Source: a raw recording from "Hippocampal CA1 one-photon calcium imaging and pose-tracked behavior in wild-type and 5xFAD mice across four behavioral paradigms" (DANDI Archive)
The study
A collection of 201 sessions from 47 mice, made for asking how CA1 cells represent place, movement, objects and context across days, genotypes and treatments (saline or the NMDA-receptor blocker MK-801).

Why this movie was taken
It is one recording of many, not chosen for what it shows. Wild-type female F26, 11 months, moves freely in a chamber explored two weeks earlier; one week earlier she got a footshock there, then MK-801 (0.3 mg/kg). No shock or injection today. Dorsal CA1 is filmed through a GRIN lens with a head-mounted miniscope; GCaMP6s brightens as calcium rises. Left: fluorescence. Right: local dF/F above each pixel's 30th percentile, diffuse background removed, black 0 to white +24.7%; field-wide changes show only on the left. The 59.43 s clip starts 202 s into the session; 178 frames, about 0.34 s apart, each averaging 10 raw frames, so fast events are blurred. Pixels 2.5 µm. Rigid motion correction; no bleaching correction stated. Behaviour is not visible; scored freezing: 8.5-9.5, 17.1-18.3, 24.5-25.6, 49.3-51.5 s.

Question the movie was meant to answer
Which parts of the field change in calcium signal, when, and does this relate to moving or freezing?

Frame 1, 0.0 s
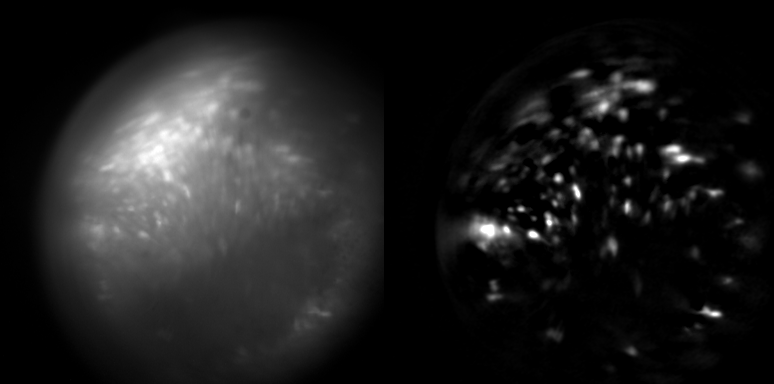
Pyramidal cells in dorsal CA1 pack their cell bodies into a thin sheet. Their spikes open voltage-gated calcium channels, and NMDA receptors and dendritic spikes add calcium during strong input. GCaMP6s binds that calcium and brightens, then fades over roughly a second or more, so each flash reports a recent burst better than single spikes. In other work, CA1 cells fire sparsely, many at particular places during movement, with different groups active during pauses. The sensor is driven here by the ubiquitous CAG promoter, so interneurons may contribute, and so may a few astrocytes, which this promoter can also label (PMC8426581). Here the mouse is back, undrugged, where she was shocked a week ago, and the question is whether the active set changes between moving and freezing.

At this moment, outside any scored freezing, a scattered subset of cells holds raised calcium: compact, soma-sized spots stand out at very different strengths beside silent neighbours. The strongest is a cluster at the edge of the field, whose broad halo probably includes out-of-focus cells or neuropil. Streaks in the brightest band of tissue may be obliquely viewed somata or processes. That band's high raw fluorescence reflects expression and focus as well as activity, and the dim central zone probably has few labelled cells in focus. Dimmer spots may be only slightly above baseline, partly through uncorrected bleaching. One frame cannot show which cells are rising or decaying.

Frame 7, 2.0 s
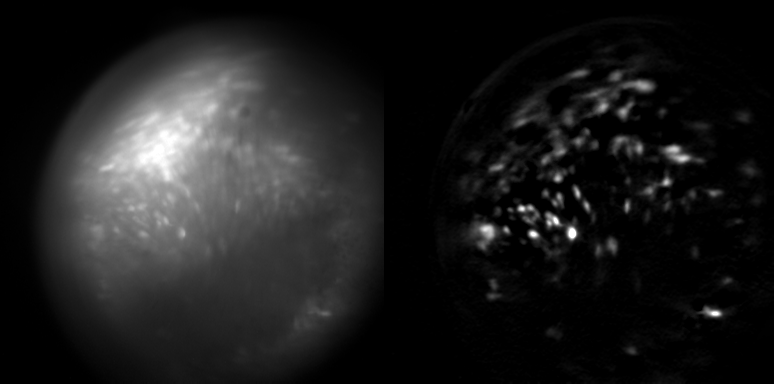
The active set is turning over cell by cell, outside any scored freezing. One soma inward from the edge cluster goes from barely visible at 0.3 s to the brightest spot in the field by about 1.3 s, and is still at that level or higher at 2.0 s. Such a climb over more than a second probably reflects repeated spikes or bursts whose calcium adds up faster than GCaMP6s releases it; passage through a place field could do this, but position is unknown. A neighbouring pair of cells is brightest earlier, around 0.7-1.3 s, then weakens, while small cells beside them brighten only by 1.7-2.0 s.

Meanwhile the edge cluster fades steadily, halo included, losing about two fifths of its rise in 2 s, as expected when firing stops and calcium is cleared. Several cells across the field also dim. In the raw signal the dense band brightens broadly by 2.0 s, by only about 2%, perhaps from shared neuropil or out-of-focus activity; removing that diffuse rise could exaggerate some of the local dimming.

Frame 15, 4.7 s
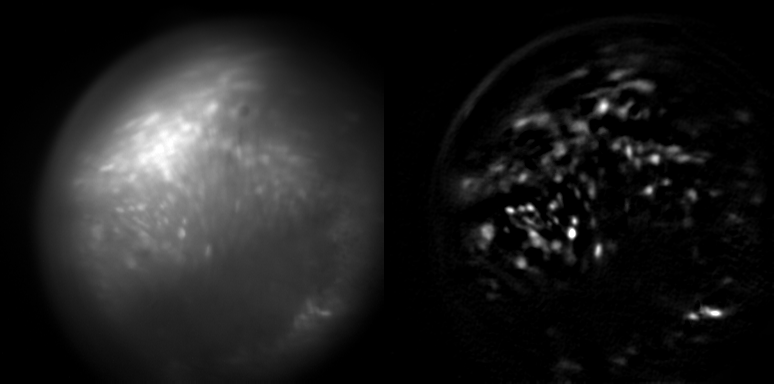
New CA1 cells join the active set one after another while an earlier one stays on, all before the first scored freezing. The soma that climbed by 2.0 s keeps climbing to about 3.4 s, remaining the brightest near the edge cluster, and has lost only about a quarter of its peak by 4.7 s. That is probably continued spiking, since one brief burst would not keep the signal rising for three seconds.

A soma in the dense band rises over about a second to a peak near 3.4-4.0 s, then starts to fade. A second cell lights up beside the active one at the far edge by 3.0 s, and both stay bright. One cell touching the persistent soma switches on by 4.0 s, and another bordering the dim zone by 4.4-4.7 s. These staggered onsets argue against a single synchronous burst; changing position or other input could drive them.

A haze below the persistent soma comes and goes around 2.7-4.0 s, probably out-of-focus cells or neuropil. Within it a compact soma flares from 3.0 s, peaks at 3.4 s and has lost almost half its signal by 4.7 s, the course of a short burst and its clearance. The edge cluster keeps decaying. The lens rim also brightens, so slight residual motion may contribute to the weakest changes.

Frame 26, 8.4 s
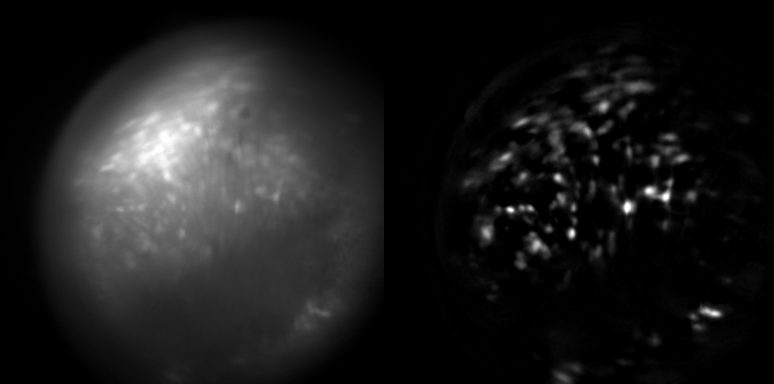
A new local group of CA1 cells switches on just as the first scored freezing bout is about to begin. One soma next to the dim central zone first appears at about 7.7 s and is among the brightest by 8.4 s, standing out in raw fluorescence too, which suggests a strong spike burst. Another cell farther along the zone rises in the same frames, beside a neighbour that has been lit since about 5.7 s and simply stays lit. The two newcomers may share input linked to stopping or to the animal's location: body motion averages much less in 8-10 s than in 6-8 s. But freezing is scored only from 8.5 s, and one pairing could be chance.

Elsewhere, turnover continues at each cell's own pace. A small group near the persistent soma is brightest around 5.0-6.4 s and declines, and the cell bordering the dim zone fades by about 7.1-7.7 s. The persistent soma is weaker but still lit after more than 6 s, consistent with repeated firing. One far-edge cell also stays bright, while its partner dims.

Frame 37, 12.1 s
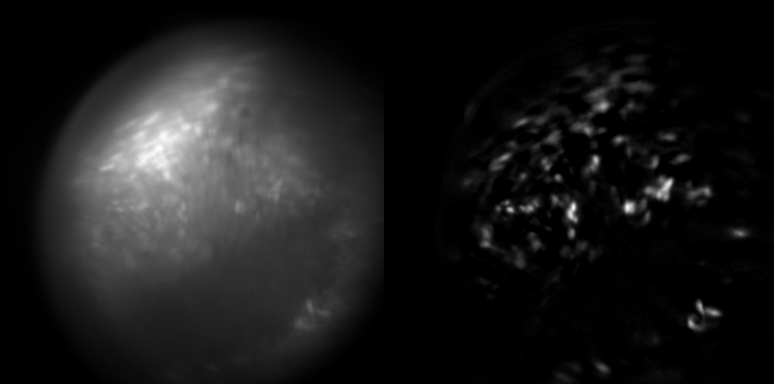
The local group beside the dim zone gains new members during the first scored freezing bout and outlasts it, so its activity is tied neither to movement nor to immobility. One soma that was almost dark at 8.4 s rises through the bout (8.5-9.5 s), becomes the group's brightest, peaks around 9.4-10.1 s just after it ends, and then declines by 12.1 s. The nearby soma that switched on at 8.4 s stays lit throughout, probably through further spiking. Slow GCaMP6s decay could carry some signal past the bout, but not the continued climb in this group.

Other cells also join within the bout. An elongated signal, probably two touching somata, appears by 8.7-9.1 s and peaks near 10.4 s, and a soma in the dense band comes on over the same frames. Another soma and one near the far edge peak only around 10.7 s, during non-freezing. Curved signals emerge beside the long-lit soma and in the far-edge group; these may be processes or obliquely viewed cells, since lens aberration can distort edge cells. Many spots weaken by 12.1 s, but no network-wide switch accompanies freezing.

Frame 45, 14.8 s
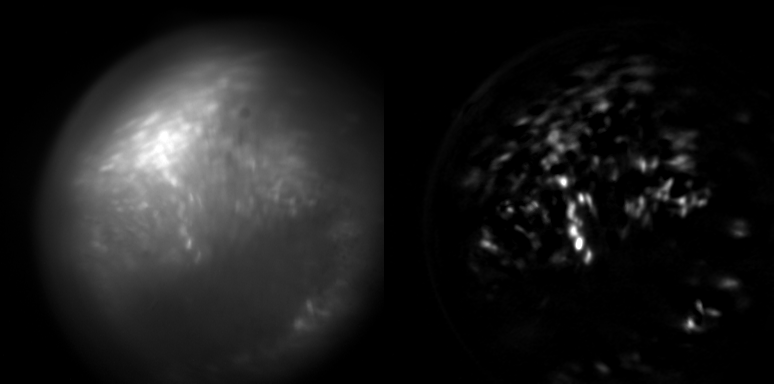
A row of CA1 cells switches on almost together, well outside scored freezing and while the mouse is moving. At 12.4 s only part of the row is active; four more spots start in the same frame at 12.8 s and reach near-full strength by 13.1-13.4 s, forming a chain from the dense band to the dim zone that is visible in raw fluorescence too. Shared input could drive such a joint onset, but one neuron's processes could also look beaded. Their later courses favour separate cells: the end spot peaks around 13.4 s and fades, its neighbour stays strong through 14.8 s, and others in or beside the row brighten only by 14.1-14.4 s.

The long-lit soma beside the dim zone fades over the same time, but at a steady pace from about 11.8 s, as calcium clearance predicts. Around 12.8-13.4 s its surroundings change pattern and several weak spots vanish, more than in a typical frame even away from the row, so a slight tissue or focus shift may contribute to the weakest changes; it would not explain the row's rises from near zero. Afterwards the pattern mostly holds, and turnover is again gradual: one far-edge cell brightens by 14.8 s as its curved neighbour weakens.

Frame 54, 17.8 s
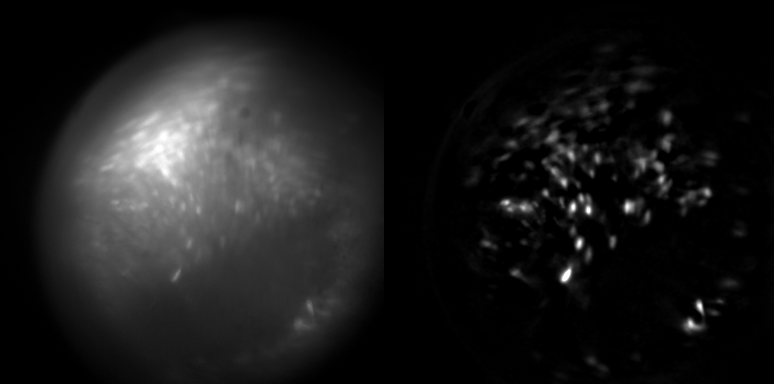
CA1 replaces much of its active set around the second freezing bout, with some cells starting before freezing is scored and others within it. The row of cells winds down unevenly: its middle links and its dim-zone end spot fade by 16.1 s, while the soma at its dense-band end and its strongest soma stay bright to about 16.8 s and then weaken. This supports separate cells rather than one beaded process. A lone soma beside the row emerges by 16.1 s, peaks near 16.8 s and remains dimly lit.

A cell at the dim zone's border is faint at 16.8 s, just before the bout (17.1-18.3 s), and the brightest in the field by 17.5 s. It stands out in raw fluorescence too, so it probably fired a strong burst. A soma across from the row also starts at 16.8 s. Inside the bout, by 17.5-17.8 s, a small cluster on the far side of the row, a soma toward the dense band, a row-side neighbour and one far-edge cell brighten, while hazy signal in the dense band weakens. Slowing or shared input could link these onsets to stopping, but a slight focus shift may add to the weaker changes, and one bout cannot separate this from ordinary turnover.

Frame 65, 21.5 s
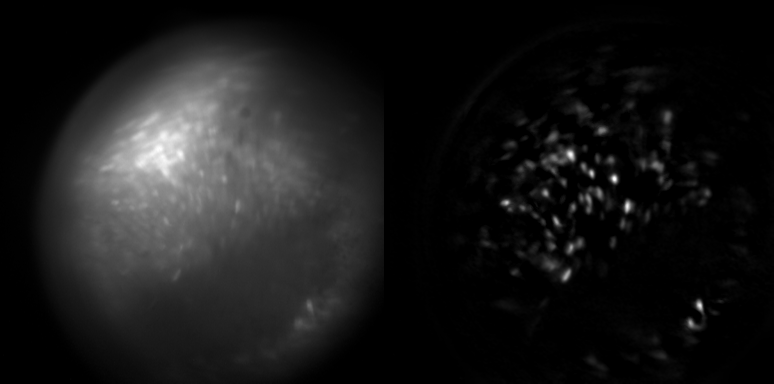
After the second freezing bout ends at 18.3 s, CA1 hands activity from cell to cell rather than switching as a whole. The soma at the dim zone's border that fired around freezing loses about 60% of its peak by 20.5 s and then holds level to 21.5 s. The fall fits calcium clearance and slow GCaMP6s unbinding after a strong burst; the plateau suggests that a little spiking follows once freezing is over.

New onsets are staggered, all in non-freezing time. By 19.1 s an already active soma across from the row strengthens sharply and becomes the brightest; it stays strong to 21.5 s, probably through repeated spiking. A curved signal, perhaps touching somata, appears alongside and is fading by 20.8 s. An adjacent pair flares by 20.1 s and weakens, and a soma near it emerges by 20.8 s and is bright at 21.5 s. Such a sequence could follow changing position, which is not shown.

Around 20.1-20.8 s the lens rim and weak background texture also change, so slight motion may explain the faintest new spots, and possibly part of the dimming at the far edge.

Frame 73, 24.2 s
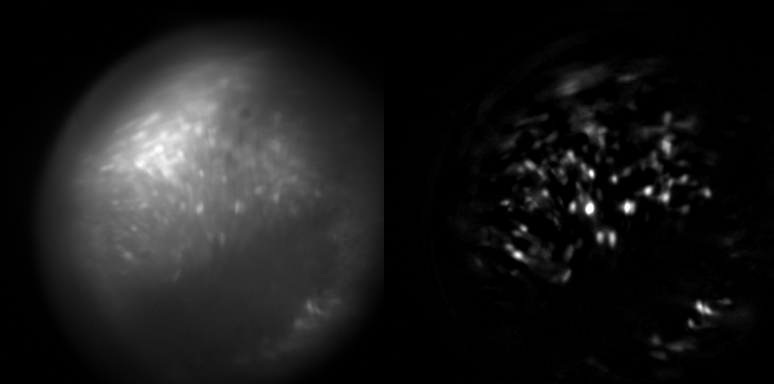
CA1 recruits new cells in two waves before the third freezing bout, so these onsets are not responses to scored immobility. By 22.5 s, an already active soma at the dim zone's border strengthens while several cells beside it switch on, forming a linked-looking group that peaks around 22.8-23.5 s. Most stay lit to 24.2 s and resolve as separate spots in raw fluorescence, favouring several somata with shared input over one branching neuron.

The second wave arrives between 23.2 and 23.8 s. A weak soma across from that border cell becomes the brightest in the field, probably through a strong burst, and two neighbours at the dim zone's edge stand out as a pair. Meanwhile, a bright soma from 21.5 s fades steadily and many weaker spots disappear.

Strong onsets again come shortly before freezing, but body motion is still high on average in 22-24 s and drops only in 24-26 s, so the first wave at least probably belongs to movement or position rather than to slowing. Similar onsets also occur well outside freezing. Hazy signal at the dense band's outer side, and some weaker losses, could reflect neuropil or slight focus change.

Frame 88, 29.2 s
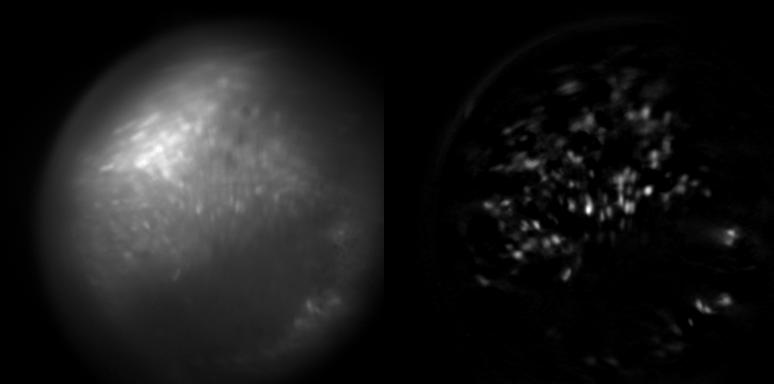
CA1 carries most of its active set through the third freezing bout, adds a few cells within it, and replaces more afterwards, so immobility itself triggers no field-wide switch. The brightest soma, lit before freezing, loses about a quarter of its signal during the bout and then holds to 28.2 s, nearly three seconds past its end. That probably needs further spiking, whereas the pair at the dim zone's edge fades smoothly from 24.2 s and is almost gone by 29.2 s, as expected from calcium clearance.

Three separated cells switch on inside the bout (24.5-25.6 s): one on the side toward the old edge cluster from 24.8 s, a soma between the two strongest cells by 25.2 s, and one farther to the side by 25.2 s. Others come later: an elongated one at the dim zone's border by 26.9 s, and a touching pair farther out that peaks around 28.2 s.

By 29.2 s a tight group lights up beside one long-lit soma, and a far-edge spot strengthens, also visible in raw fluorescence. Shared input could recruit them, but the lens rim brightens and several older cells weaken in the same step, so a tissue or focus shift probably contributes.

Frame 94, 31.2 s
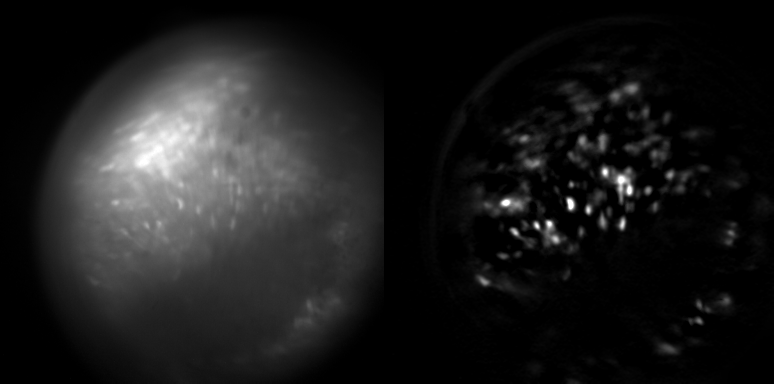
CA1 builds up a new set of strongly active cells in non-freezing time, more than three seconds after the third bout, so scored immobility is not needed to recruit it. The tight group seen at 29.2 s persists and strengthens once the lens rim dims again, which favours real activity over the focus shift suspected earlier. Its main soma peaks around 29.9-30.6 s. A narrow trail below it, lit at the same time, may be a dendrite carrying calcium from spikes, or small overlapping cells.

Another soma near the dim zone climbs from weak to very bright between 29.2 and 30.2 s, probably through repeated spiking, while its formerly brighter neighbour fades slowly. Such opposite courses show that adjacent cells are driven separately.

Farther out, a soma flares by 30.9 s and strengthens by 31.2 s, when several small cells between it and the dim zone switch on. Raw fluorescence shows these too, suggesting shared input, though the rim brightens again and slight motion may contribute.

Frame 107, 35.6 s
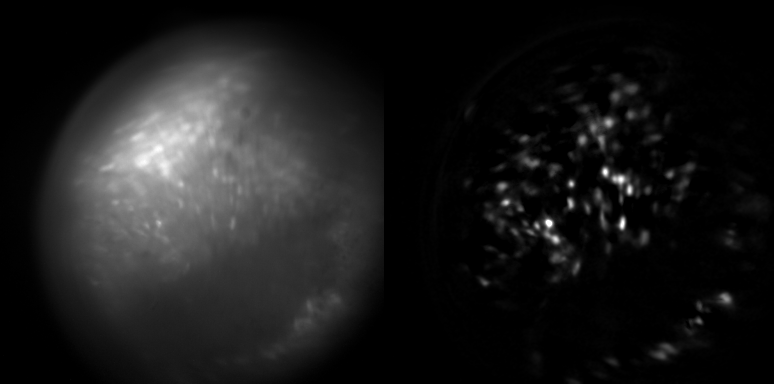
CA1 keeps one local group active while cells around it turn over, all outside scored freezing. The tight group seen since 29.2 s is still lit at 35.6 s, but its main soma peaks near 32.2 s and has lost over a third of that by 35.6 s, slower than one burst would clear, while a member beside it dims to 33.9 s and re-brightens by 34.6 s. Its cells therefore probably keep spiking, at a falling rate. The soma below strengthens to about 34.6 s and also persists, while the trail between them fades. Meanwhile the soma that climbed by 30.2 s and the one that flared farther out both decline gradually, as expected when firing falls and calcium is cleared.

The small cells beside that outer soma fade together by 33.6 s, partly perhaps through a focus shift as the lens rim dims. Two of them then reactivate in sequence: one by 34.6-34.9 s, and a neighbour that becomes the brightest at 35.6 s, probably after a fresh burst. One far-edge cell also strengthens.

In the dense band, a faint curved line appears at 33.6 s, then a hazy patch with soma-like spots develops around it by 34.9-35.6 s. The line could be a dendrite, but a slightly shifted vessel edge is also possible.

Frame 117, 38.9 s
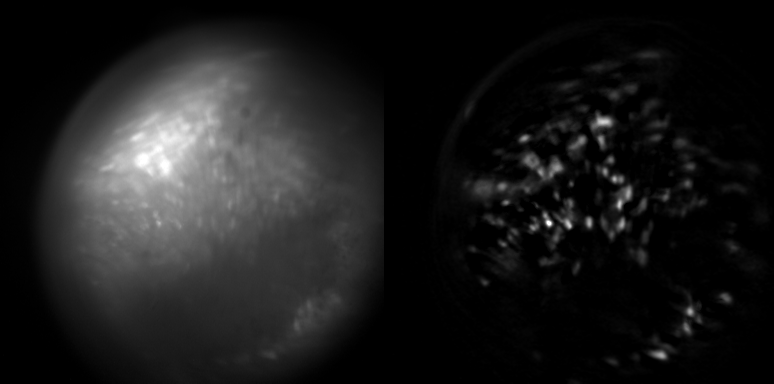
CA1 shifts its activity from the long-active local group toward the dense band, still in non-freezing time. The tight group seen since 29.2 s and the soma below it go on fading, and by 38.9 s each has lost well over half of its peak, as expected when firing falls and calcium is cleared. The brightest soma farther out holds through about 37.3 s, probably through further spiking, then weakens.

From 37.9 s the dense band recruits broad, soft patches, and its raw fluorescence rises by about 5% from 37 to 38.9 s. They are larger than the sharp somata elsewhere, so they probably combine several cells, some out of focus, with neuropil. A haze reaching the band's outer edge by 38.9 s fits that mixture. The patches keep strengthening as the lens rim dims at 38.3 s, which favours real activity.

Other cells join at 38.3-38.9 s, including one beside the fading outer soma and an elongated pair below the tight group. Fine parallel streaks farther out, and a starlike far-edge pattern, may partly reflect a tissue or focus shift.

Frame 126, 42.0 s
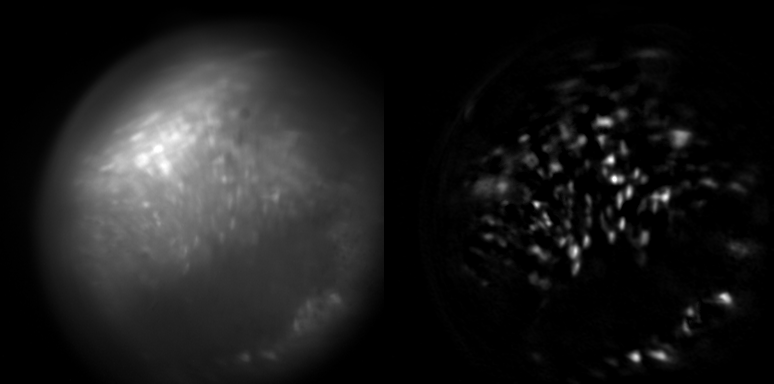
CA1 passes activity on from the dense band to separate cells nearer the dim zone, about seven seconds or more before the next scored freezing. A touching pair of somata peaks together around 40.0-40.3 s and then fades, consistent with a brief shared drive followed by calcium clearance. A soma at the dim zone's border appears by 40.0 s, becomes the brightest at 41.0 s and is already weaker by 41.6 s, probably after one strong burst. Two cells on the dense-band side of the pair strengthen in turn, by 41.0 and 41.6 s, and another group beside it brightens by 42.0 s.

The dense band's soft patches weaken and its raw fluorescence falls, so that broad recruitment was temporary. A blurred patch on the opposite side grows steadily from 39.6 s, probably an out-of-focus cell or group. One far-edge cell also brightens by 41.0 s and another strengthens.

The parallel streaks and starlike pattern fade as the lens rim dims, so focus change probably contributed to them.

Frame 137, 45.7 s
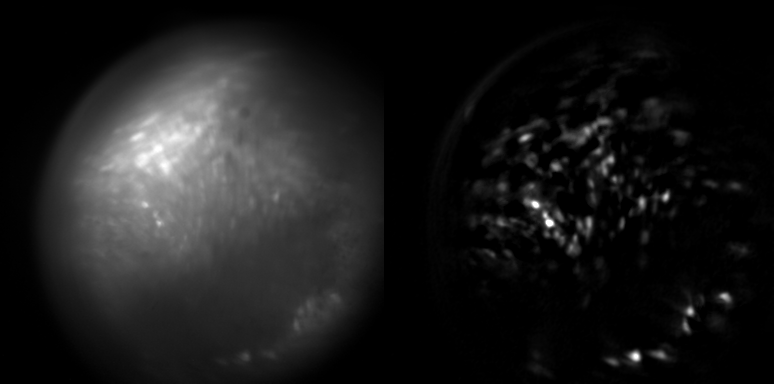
CA1 moves its strongest activity to a group of cells on the dense-band side of the dim zone, more than three seconds before the next scored freezing. Body motion has just fallen sharply, from an average index of 336 in 40-42 s to 65 in 42-44 s, so the mouse is nearly still although no freezing is scored, and an effect of stopping cannot be excluded. One soma there goes from a weak, streaky signal at 42.6 s to the brightest in the field by 43.3 s, with several neighbours and a V-shaped pair, probably two touching somata, rising alongside. Raw fluorescence shows it too, so a strong burst is likely. It stays bright to 45.7 s, which suggests further spiking, while the V-shaped pair weakens. An adjacent soma switches on sharply only at 45.3-45.7 s, so the group shares timing only in part.

Across the field, a border cell peaks at 42.6 s and then fades slowly, and the cells prominent at 42.0 s, including the blurred patch, also decline, as expected from calcium clearance. Soft signal in the dense band builds from 43.3 s, probably from several overlapping cells and neuropil.

The lens rim brightens by 45.0-45.7 s as the starlike far-edge pattern returns, supporting a focus shift there.

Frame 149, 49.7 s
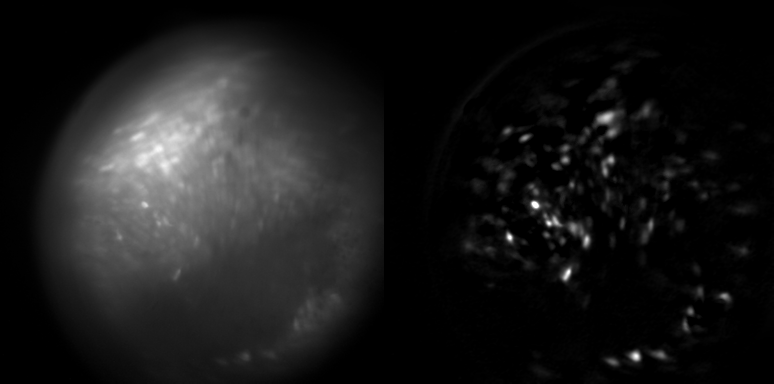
CA1 recruits three separated cells before the fourth freezing bout (from 49.3 s), so their onset again precedes scored immobility. A soma to the side of the active group emerges at 48.0-48.4 s and is bright by 49.0 s; one beside the group and an elongated one at the dim zone's border follow at 48.7 s and are clear by 49.0 s. The border cell strengthens further at 49.7 s, early in the bout. All three stand out in raw fluorescence and stay lit as the lens rim brightens and then dims, which favours spike bursts over a focus shift. Slowing could provide shared input, but the first starts more than half a second before the others, and similar onsets have also occurred far from freezing.

Before that, turnover was staggered: a touching pair nearer the dense band flares at 46.3 s and persists more weakly, while an elongated cell peaks around 47.0-47.7 s. Of the group's two strongest somata, one stays bright throughout, probably through continued spiking, while the other fades as calcium clears. A soft patch in the dense band strengthens by 49.7 s, possibly overlapping cells.

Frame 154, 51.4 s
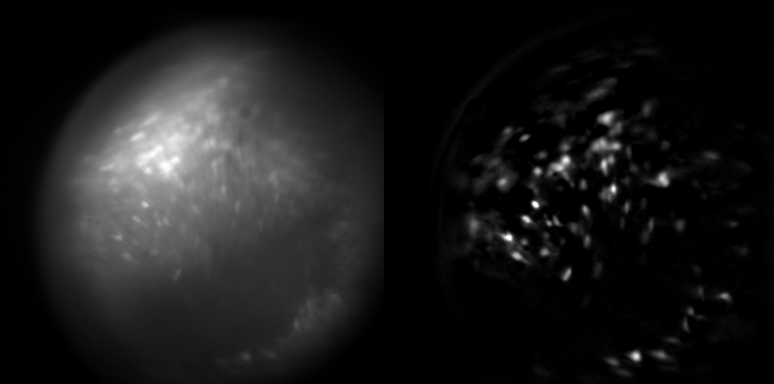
CA1 recruits cells one after another within the fourth freezing bout, as it did in the earlier ones but over a longer stretch of immobility. An elongated soma beside the one that switched on just before freezing emerges by 50.0 s and stays bright from 50.7 s, and another appears next to it by 51.0 s. Toward the dense band, a small cluster brightens from 50.4 s and spreads to adjacent cells. Farther across, one soma rises by 50.4 s and a second goes from faint at 50.7 s to bright by 51.4 s. The dense band's raw fluorescence also rises, so shared input or neuropil may contribute.

In other work, sharp-wave ripples activate CA1 groups during pauses, and place cells keep signalling location during immobility at lower rates (PMC13400744). Either could contribute, but these onsets span over a second and the frame averaging cannot resolve ripples. Turnover continues alongside: the border cell and several members of the older active group fade as calcium clears, while that group's brightest soma persists, probably through further spiking. The far-edge group hardly changes, so the field does not switch as a whole.

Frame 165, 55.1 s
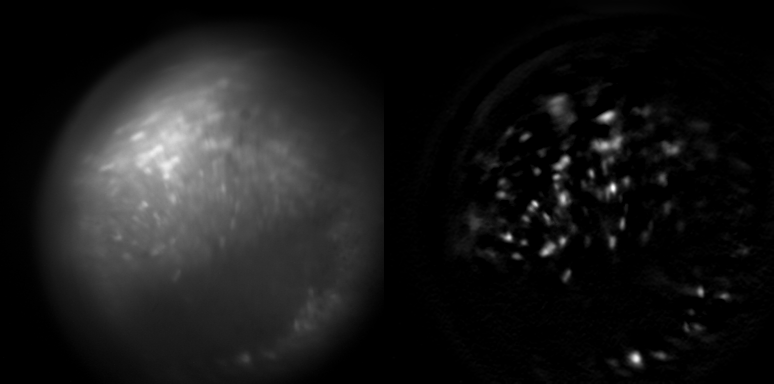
CA1 keeps the set recruited during freezing for about two seconds after the bout ends, then brings in new cells one by one, so resuming non-freezing does not switch the field at once. Through 53.1 s most of these cells only fade, as expected from calcium clearance and slow GCaMP6s decay. A few somata nearer the dim zone stay bright to about 54.4 s, probably through further spiking.

New onsets begin at 53.7 s with a soma between two fading groups. By 54.4 s a pair at the dim zone's border and an elongated soma join. By 55.1 s a soma beside the dense-band cluster brightens, and one that was active during freezing and had faded becomes bright again. This suggests a fresh burst, showing that cells are not tied to one behavioural state.

A soft patch at the dense band's outer side grows from 53.7 s, probably out-of-focus cells or neuropil. As the rim brightens at 55.1 s, several far-edge cells dim together while the brightest persists, so a focus shift may contribute.

